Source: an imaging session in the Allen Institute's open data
# Wet licks and dry licks in the upper layers of motor cortex

This mouse was meant to learn to drive one neuron in its motor cortex, and so pull a water spout to its mouth. In this session it did not improve. Four trials in five ended without water, and in 30 of those 165 failures the mouse licked a spout that had stalled just within reach. This created a comparison that a skilled mouse would seldom offer: many bouts of licking that found nothing, mixed with bouts that found water.

Neighbouring neurons treated the two as different events. One fired through both. One fired within about a tenth of a second of the first wet lick and all but ignored dry licks. A third did the reverse, building up during fruitless licking and shutting off when water came. Others marked the middle and the end of a drink. The neuron that actually earned the water belonged to none of these groups, and it was nearly silent while the mouse drank.

## The circuit and the experiment

Layer 2/3 of motor cortex combines input from sensory cortex, thalamus and other frontal areas, and feeds the deeper neurons that project to the brainstem and spinal cord. The field studied here lay at the top of this layer in primary motor cortex, 125 micrometres below the surface. Its nominal position is within about a millimetre of the tongue and jaw area, where neurons encode lick direction and are needed for licking to the opposite side (Mayrhofer and colleagues, 2019, Neuron).

The mouse, a male about three months old, carried the red calcium indicator jRGECO1a, which in such lines labels mainly excitatory pyramidal neurons (Dana and colleagues, 2018, PLoS One). It had also received a virus to put a green indicator in cholinergic axons, and the records do not state which colour was measured. The 40 hand-picked spots followed here were nearly all the size of cell bodies and mostly flashed independently, so they are taken to be cortical neurons. A "burst" below is a calcium transient well clear of the noise, probably several spikes. Sizes are percentage rises over resting fluorescence.

One cell, the conditioned neuron, controlled the spout. Each trial began with the spout withdrawing and a tone. Whenever the cell's brightness exceeded a threshold, the spout stepped closer. Nine steps, about 6 millimetres, within ten seconds made water available, and the next lick released it. In 39 minutes the mouse completed 208 trials and was rewarded on 43. It also made 31 dry bouts of three or more licks, with the spout one to four steps short.

All the measurements come from this one session, and each named cell is a single neuron. No video of the pupil or body is available, so arousal could not be measured and licks count only when they touched the spout.

## 1. One neuron marks the first wet lick

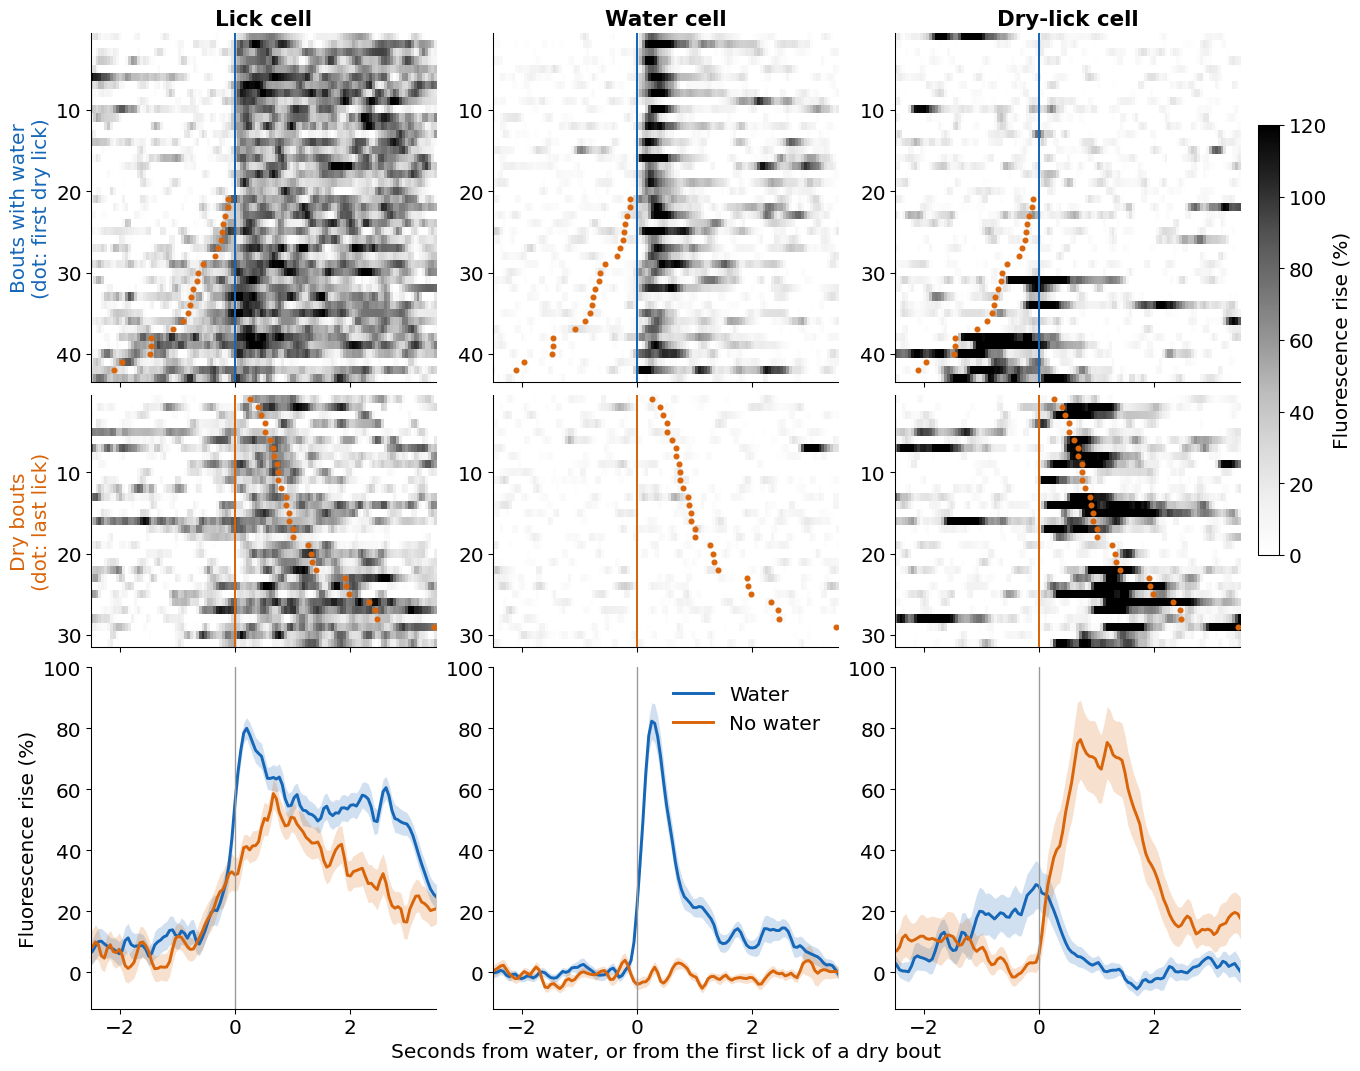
Each row in the upper panels is a bout of licking, with darker shades for more activity. The lick cell, on the left, behaves as one expects in motor cortex. It burst in 41 of 43 rewarded bouts and 24 of 31 dry ones, and it was already rising before the tongue touched the spout in dry bouts.

The water cell, in the middle, burst at 37 of the 43 rewards and in only 1 of the 31 dry bouts. It came on within about a tenth of a second of the lick that released the water, which is as finely as the timing is known, and peaked at about 80% a quarter of a second after that lick. By 0.6 seconds it had fallen to half, although drinking went on. It was not reserved for water: nearly half its bursts, generally smaller ones, came away from any recorded licking.

Two accidents of the task narrow down what triggered it. In 15 bouts the mouse had already been licking for over half a second when the water came. The cell stayed flat through the dry licks and rose at the water in all 15, on average from 2% to 55%. So it does not signal the start of licking. On two other trials the spout arrived but the tongue did not touch it for 2 and 9 seconds. Both times the cell waited for the lick. So it does not signal the spout's arrival either.

Such speed suggests a sensory input, perhaps touch from the tongue relayed through somatosensory cortex. An abstract reward signal fits less well, because the response grew as the spout came closer. It was absent in 111 dry licks one step short, 50% at the goal, and 90% when the spout had overshot towards the mouth, though the water was the same. No dry lick ever met a fully forward spout, so the cell may report the first firm contact rather than the water itself.

## 2. Another neuron fires when licking finds nothing

The dry-lick cell, on the right of the figure, burst in 24 of the 31 dry bouts. It did so in only 2 of the 20 bouts in which the very first lick brought water. It produced 29 bursts a minute during dry licking, against 2.4 during drinking and 2.6 when the mouse was not licking. This is the opposite of what the rate of licking would predict, because the mouse licked faster when drinking: 6.3 licks a second against 4.5.

The cell was also late. It reached half its peak 0.4 seconds after the first dry contact, half a second behind the lick cell, and was most active around the last lick of the bout. When water arrived in the middle of a dry bout, its signal dropped from 77% to 10% within a second.

The delay would suit a neuron that gathers evidence over two or three licks that the effort is failing. There is a precedent in monkeys, where about 8% of primary motor and 25% of premotor neurons fired more after unrewarded reaches, even when the movements were matched (Ramkumar and colleagues, 2016, PLoS One). Here the movements were not matched. Dry licks had further to go, so the cell might instead help produce a long, searching reach of the tongue. Its response hardly changed between one and three steps short (62 to 65%), which argues mildly against a code for distance. On the other hand, about half its bursts came away from any recorded licking. These could be licks at empty air, or something unrelated.

Both cells kept their preferences in both halves of the session. Brain movement is an unlikely cause, since the tissue, checked once a second, shifted by less than a micrometre on average, and about equally in wet and dry bouts. Nor were the two cells alone. One second of activity in all 40 cells identified 65 of 74 held-out bouts as wet or dry, and 62 without these two, where chance gave about 38.

## 3. Different cells cover the start, middle and end of a drink

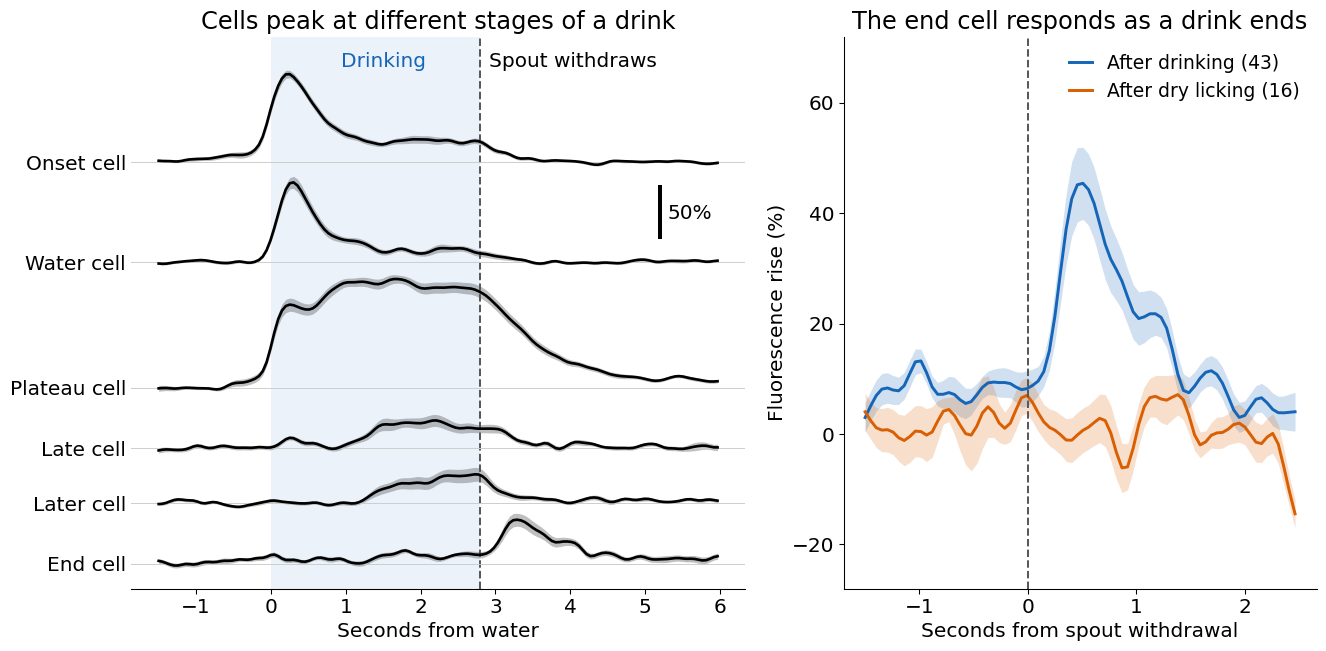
Fourteen of the 40 spots rose by more than 10% at some stage of drinking or just after it, each with its own repeatable timing. Their peak times were nearly identical in odd and even rewards (correlation 0.98). One was a speck only 3 micrometres across, probably not a cell body.

Onset cells, the water cell among them, peaked within 0.4 seconds. A plateau cell burst at all 43 rewards and held a level about 110% above rest until the spout withdrew, 2.8 seconds after the water. Dry licking drove it only a third as strongly. Two late cells joined after about 1.3 and 1.6 seconds, each on 21 of the 43 drinks.

Last came an end cell, which peaked about half a second after the spout withdrew. It burst after 20 of 43 drinks, and occasionally away from licking. The same tone and a shorter withdrawal followed failed trials, yet the cell burst after only 6 of 164 failures, and after none of the 16 in which the mouse had just been licking. It may mark the end of drinking, or the feel of the spout leaving the mouth.

The averages resemble a chain in which each cell triggers the next, but single drinks do not support that. The two late cells varied independently of each other, and neither predicted the end cell (correlations between −0.22 and 0.07). The end cell did follow the plateau cell, firing more after a strong plateau (0.59). A reasonable guess is that each cell follows its own part of the act, such as contact, lapping, swallowing or closing the mouth, and that the order comes from the behaviour.

## 4. The drinking cells stay loosely coupled between bouts

Over the whole session, the five cell bodies most strongly driven at the start of a drink looked like a tight assembly. Their median pairwise correlation was 0.52, against 0.055 for all pairs. Most of that came from licking itself. In the four fifths of the session away from recorded licks it fell to 0.15, still three times the value for other pairs.

The cells also ignited together in those quiet stretches. Pairs of them burst within 0.4 seconds of each other 45 times, where chance would give about 5. The lick cell, the plateau cell and two onset cells supplied 40 of these coincidences, while the water cell mostly stayed out. The water cell and the dry-lick cell were uncorrelated.

Cells that excite each other would behave this way, but so would cells sharing an input during mouth movements that never touch the spout. The second seems likelier, because the correlation shrank to 0.08 when the spout was far away and there was little reason to lick.

The conditioned neuron had its own loose company. Two cells joined 20 and 19 of its 147 bursts, where chance would give about 5 and 4. Each also had large bursts alone, so neither was the same cell seen twice. The conditioned neuron was almost uncorrelated with the five drinking cells, with values from −0.02 to 0.12.

## 5. The rest of the population flashes at water, then bursts less

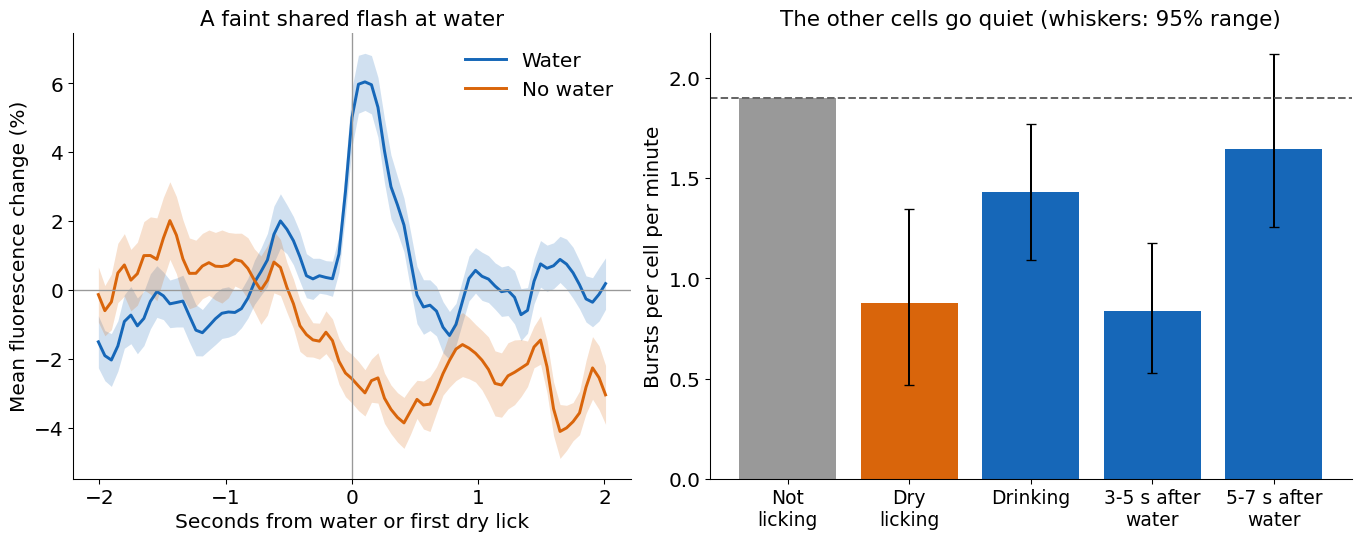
At the moment of water, the 22 cells outside all these groups brightened together by about 6% for less than half a second. Twenty of the 22 moved upward, whereas dry licking dimmed them slightly. The flash is too faint and widespread to credit to spikes in these cell bodies. It may come from the surrounding mesh of axons and dendrites.

Other work offers candidates for a brief, broadcast signal. Reward activates cholinergic neurons of the basal forebrain (Hegedüs and colleagues, 2022, iScience), whose axons were labelled in this mouse and could leak light into the signal. It also recruits VIP interneurons, which release pyramidal cells from inhibition, throughout the cortex (Szadai and colleagues, 2022, eLife). But like the water cell's response, the flash was larger when the spout overshot, 9% against 5%. Input driven by touch, or a brief jolt of the tissue, therefore fits at least as well as reward.

The longer-lasting effect was suppression. These 22 cells, the conditioned neuron and its two companions normally burst 1.9 times a minute each. The rate fell to 0.9 during dry licking and, less convincingly, to 1.4 during drinking. It was 0.8 between three and five seconds after water, just after the spout withdrew, and was recovering two seconds later. No such dip followed failed trials.

The conditioned neuron gave only one clear burst in the five seconds after water, over all 43 rewards. Its usual rate predicts 14, or about 8 allowing for the lull that follows its bursts anyway.

Brain movement could account for the slight steady dimming, but the loss of bursts remained when that shared dimming was discounted. One guess is local competition, in which active licking cells recruit inhibitory interneurons that hold down their neighbours, although the suppression was clearer after the drink than during it. A change in arousal, or a pause in whatever other movements these cells serve, would look the same.

## 6. The conditioned neuron earned the water but did not learn

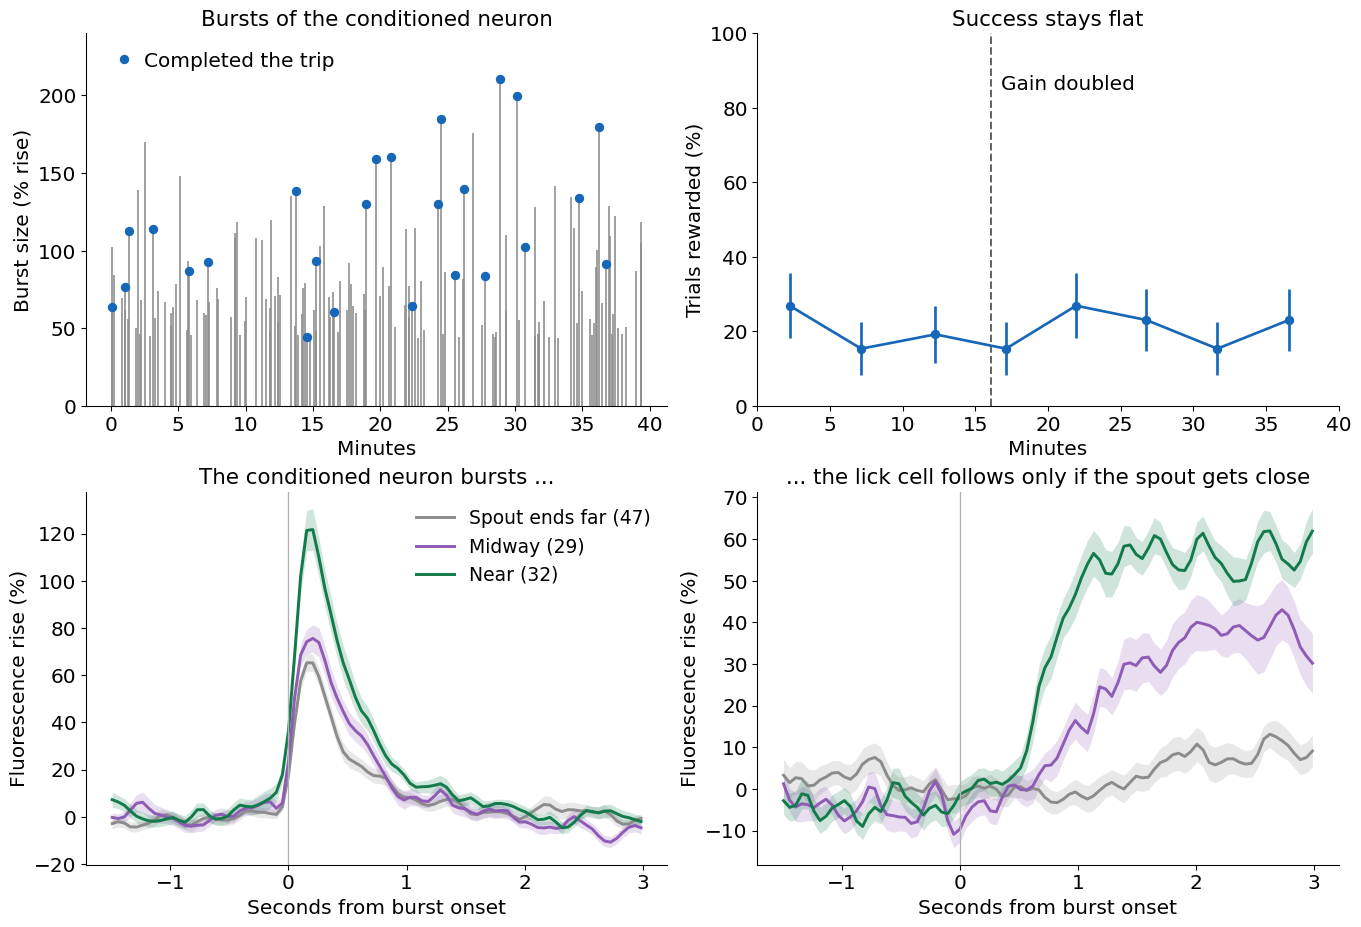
Water seldom came without a burst from the conditioned neuron. Of 106 trials containing a burst, 41 were rewarded, against 2 of 102 without one. But the bursts did not become more frequent: there were 80 in the first half of the session and 67 in the second. Their size showed no trend. The very largest, above 125%, went from 8 to 13, a change well within chance. Successive quarters of the trials yielded 11, 9, 13 and 10 rewards. The cell's activity before the task is unknown, as is the mouse's earlier training.

The cell also ignored the structure of the trial. Its bursts were spread evenly over the ten seconds, and neither it nor any other cell responded reliably to the tone on trials that followed a failure. A simulation of the apparatus, fed this cell's activity shifted randomly in time, earned 42 to 45 rewards. The mouse earned 43.

This differs from the usual result. Across 78 sessions of this task with a different indicator, conditioned neurons increased their activity within minutes, and success rose by about 23% within 40 trials (Daie and colleagues, 2026, bioRxiv preprint).

The feedback here was poor in two ways. First, the signal was so noisy that half or more of the spout's steps fell outside any detectable burst. Even on trials with no burst, the spout made about four of its nine steps. Second, the cell's resting fluorescence faded by 14%, as fluorescence did across the field, so the fixed threshold became steadily harder to reach. At 16 minutes the spout's sensitivity was doubled, yet success was 20% before and 21% after. In the simulation the two changes roughly cancel: without the doubling, the later trials would have yielded about 8 rewards instead of 25.

It is a guess that this unreliable feedback prevented learning. With only about one reward a minute, the circuit also had few successes to learn from.

## 7. The licking cells follow the spout, whatever moved it

A mouse that treated the conditioned neuron's burst as its own action might prepare to drink whenever that burst occurred. The lower panels of the last figure show no sign of this. When a burst left the spout far away, within its first four steps, the lick cell did not respond over the next second or so. The tongue touched the spout after 1 of these 47 bursts, though it could probably not have reached so far. When the spout ended midway, licking followed 13 of 29 bursts. When it ended within two steps of the goal or beyond, licking followed all 32. The first lick typically came a second after the burst began.

Larger bursts move the spout further, but size was not the explanation. Among bursts of similar size, the lick cell rose by 1%, 28% and 63% for far, midway and near endings. A burst was not even necessary. When steps without any detectable burst brought the spout near, the mouse licked on 13 of 19 occasions. It was evidently attending to the spout, and it collected every reward it was offered.

The path from the conditioned neuron to its licking neighbours therefore seems to run through the outside world. The neuron moves the spout, the mouse senses it, perhaps with its whiskers or by the sound of the motor, and licking begins. The behaviour did change in one respect. Failed trials ending midway drew licks on 7 of 21 occasions in the first ten minutes, and on 2 of 39 afterwards. The mouse may have learned which distances were worth trying, or it may simply have become less eager.

## What this says about the circuit

In this patch of motor cortex, a minority of the chosen neurons distinguished the stages of licking: under way, finding water, finding nothing, and finished. The other cells burst about half as often during dry licking and just after a drink. Whether the wet and dry signals report the outcome itself, or the different sensations and tongue movements that go with a near or distant spout, remains open. Withholding water with the spout fully forward would help separate the two.

Either way, activity that distinguished wet licks from dry ones was present in the same small field as the conditioned neuron, typically within about a second of the bursts that earned water. Over 43 rewards, that was not enough to make the neuron fire more.

